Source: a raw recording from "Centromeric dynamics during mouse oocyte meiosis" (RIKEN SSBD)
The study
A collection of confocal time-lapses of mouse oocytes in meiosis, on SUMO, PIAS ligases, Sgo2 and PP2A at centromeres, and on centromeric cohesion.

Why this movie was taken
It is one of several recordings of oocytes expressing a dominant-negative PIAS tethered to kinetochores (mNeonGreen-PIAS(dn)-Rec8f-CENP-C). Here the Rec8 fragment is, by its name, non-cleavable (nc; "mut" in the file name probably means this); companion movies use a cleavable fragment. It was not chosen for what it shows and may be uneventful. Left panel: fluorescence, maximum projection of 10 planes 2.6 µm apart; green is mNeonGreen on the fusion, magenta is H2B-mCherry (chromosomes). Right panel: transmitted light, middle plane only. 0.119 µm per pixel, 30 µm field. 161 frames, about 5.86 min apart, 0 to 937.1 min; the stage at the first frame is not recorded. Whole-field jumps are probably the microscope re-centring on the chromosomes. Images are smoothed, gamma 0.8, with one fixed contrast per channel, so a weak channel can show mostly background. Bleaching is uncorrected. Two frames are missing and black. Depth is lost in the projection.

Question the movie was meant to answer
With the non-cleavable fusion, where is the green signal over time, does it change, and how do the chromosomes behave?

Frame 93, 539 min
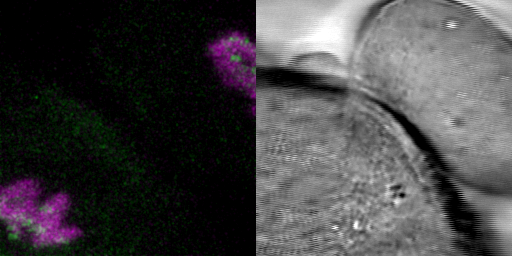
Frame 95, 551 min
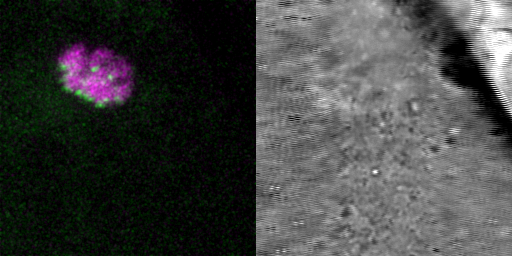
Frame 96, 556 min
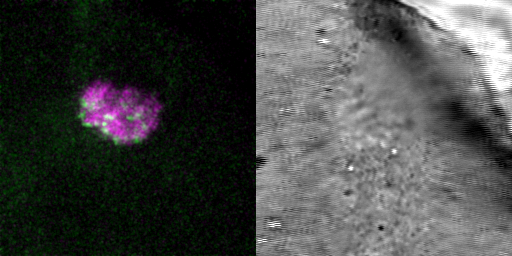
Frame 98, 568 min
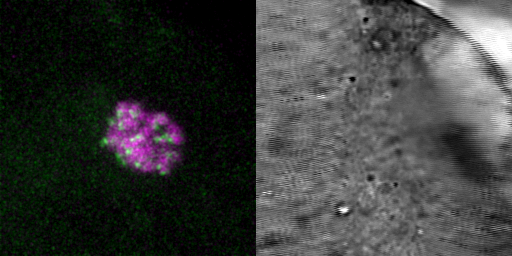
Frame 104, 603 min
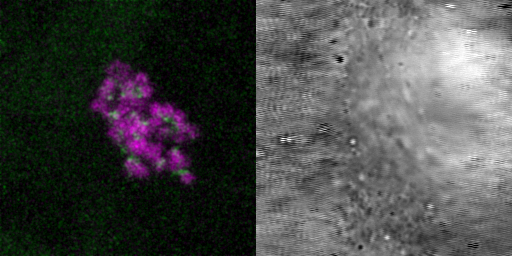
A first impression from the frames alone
The fusion signal rises on chromosomes after anaphase I and falls as they spread. Seen: after hours of decline, mNeonGreen foci are brighter at 551-586 min. The measured ratio to H2B-mCherry peaks near three times the plate value at 580 min and returns near it by 603 min. Total H2B does not fall in parallel, and bleaching cannot produce a rise. Established: CDK1 activity dips between the two meiotic divisions, and CDK1 phosphorylation can promote CENP-C binding in other systems, which would predict the opposite change. Inference: phosphatase activity may expose another binding mode or slow release. Packing, overlap and a shallower position may also contribute.

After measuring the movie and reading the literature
Kinetochore-tethered PIAS brightens transiently between the two divisions
In one mouse oocyte, a glowing kinetochore-anchored SUMO-ligase fusion clearly became about two to three times brighter per unit of chromosome signal after the first meiotic division and then dropped back; three sister movies agree only in part, because their rise depends on how background is removed.

Between the two meiotic divisions CDK1 activity dips and returns (established knowledge). In L9 the kinetochore-tethered PIAS fusion, dimming since nuclear envelope breakdown, brightens over the first hour after anaphase I and dims again as chromosomes spread for meiosis II.

What could not be tested comes first. There is no stable centromere marker, raw stack, CENP-C-only construct or CDK1 readout. Of the two cleavable movies opened, L32 loses its chromosomes at anaphase and L29 never divides. The cause, and any need for an uncut linker, are untested.

The observation holds in L9. Green per H2B went from 0.175 to 0.52 at 580 min and back to 0.19. One segregated half carried over twice the green of the whole plate, while its H2B barely changed as green later vanished. The result survives four mask choices, no background subtraction (0.28, 0.56, 0.36) and a small-structure measure. The word 'foci' needs correcting: foci brighten, but so does the space between them, and blurred, crowded foci could make half of that haze.

Repetition is weaker than it first looks. With subtraction all four non-cleavable oocytes rise. Without it three of four do, at 2.0, 1.3 and 1.2-fold, and L10 does not rise. Cytoplasmic green around the chromosomes falls at anaphase in those three sister movies, so subtraction exaggerates their rise; in L9 it does not fall. Undivided L29 shows how bright cytoplasm can make the subtracted ratio swing. The fall is firmer: in three of three followable oocytes, and in L10 and L21 between frames matched for area and H2B, without subtraction. So it is not decondensation alone.

Could the projection have made it? In part. Overlap feeds the haze, and depth may explain up to about 2-fold in L9 on a generous allowance, against 3.7-4.3-fold measured. Packing cannot add light to a maximum projection. H2B-matched frames exclude bleed-through.

I infer real reversible loading, about 80% likely in L9 and 60% in general. The fusion contains PIAS, and the source study concerns a post-anaphase SUMO pathway (through PMC12436617); from memory, native PIAS is enriched near centromeres at this stage. The nearest paper I opened, PMC6679583, shows an anaphase I peak of SUMO and a similar PIAS pattern in worm oocytes. So the tag may simply report PIAS behaviour. Alternatively, dephosphorylation favours binding by the CENP-C fragment, as it does for RepoMan in mitosis. The source's Figure 4 could not be read and may already plot this signal.

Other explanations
1. Background subtraction against falling cytoplasmic green (chromosomes entering the polar body or cortex). Could be the whole rise in L10 and much of it in L21 and L27. Under 5% for L9, where background did not fall.

2. Packing and projection overlap. About 10% as the whole cause in L9; certain as a contributor to haze. Packing cannot add light to a maximum projection; the L9 packing bound is 111k against 244k. L9 itself has no area-and-H2B-matched pair; the L10 and L21 pairs show the fall without a packing change.

3. Depth. About 8% in L9. The H2B gain is 1.5x and persists after green has fallen. L10 (gain 1.96x, squared-depth allowance 1.62x) is only just above it.

4. Bleed-through, bleaching, display scaling. Under 2%.

5. New translation. About 5% as sole cause; it does not explain the fall within about 25 min.

6. If real, its source: (a) PIAS moiety following normal telophase recruitment, about 45%; (b) CENP-C fragment or general dephosphorylation favouring binding, about 40%; (c) other, about 15%. Untested.

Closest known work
Nearest that I opened: PMC6679583 (passages). In C. elegans oocytes GFP-SUMO rises after anaphase I onset and then drops sharply, and the PIAS orthologue GEI-17 shows a similar pattern. Same: a transient anaphase I rise of PIAS. Differs: between segregating chromosomes and in the central spindle, about 100 s, no CENP-C tether. Left as new: an hour-scale rise on mouse chromosomes of a CENP-C-anchored fusion, and its loss without decondensation.
- Ding et al. 2018: no PMC copy found, not opened. Same constructs by file name; whether it quantifies this is unknown.
- PMC12436617 (passages): summarises Ding et al. and the proposal that cyclin B1-CDK1 only partly recedes between the divisions. No PIAS imaging in the passages read.
- PMC4703885 (one summary passage): RepoMan is recruited in bulk to mitotic chromosomes after CDK1 inactivation at anaphase. Similar switch; other protein, no second M phase.
- PMC10721191 (abstract only): a dynamic CENP-C population in Drosophila oocyte prophase. Different stage.

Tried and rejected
- My first claim of a real 1.8-3-fold rise in 4 of 4 oocytes was narrowed: without subtraction it is 3 of 4 and absent in L10.
- Focus-only and chromatin-only readings were both rejected: green rises between foci, but wings explain half or more of that haze.
- L32 as proof of cleavage dependence: rejected. Its chromosomes left the field at anaphase +4; 0.12 at +3, 0.17 on an edge fragment at +4.
- L29 as a clean no-rise control: rejected. No anaphase-like H2B drop after frame 60, but its subtracted ratio falls below zero and recovers as chromatin sits darker than bright cytoplasm.
- L9 frames 90-93 not used for totals: both sets in view or cut by the edge.
- L21 averages mix sets (apparent polar body, then oocyte from about frame 98), so its unsubtracted 'post' value, 0.333, shows no fall; only same-set matched frames were used for it.

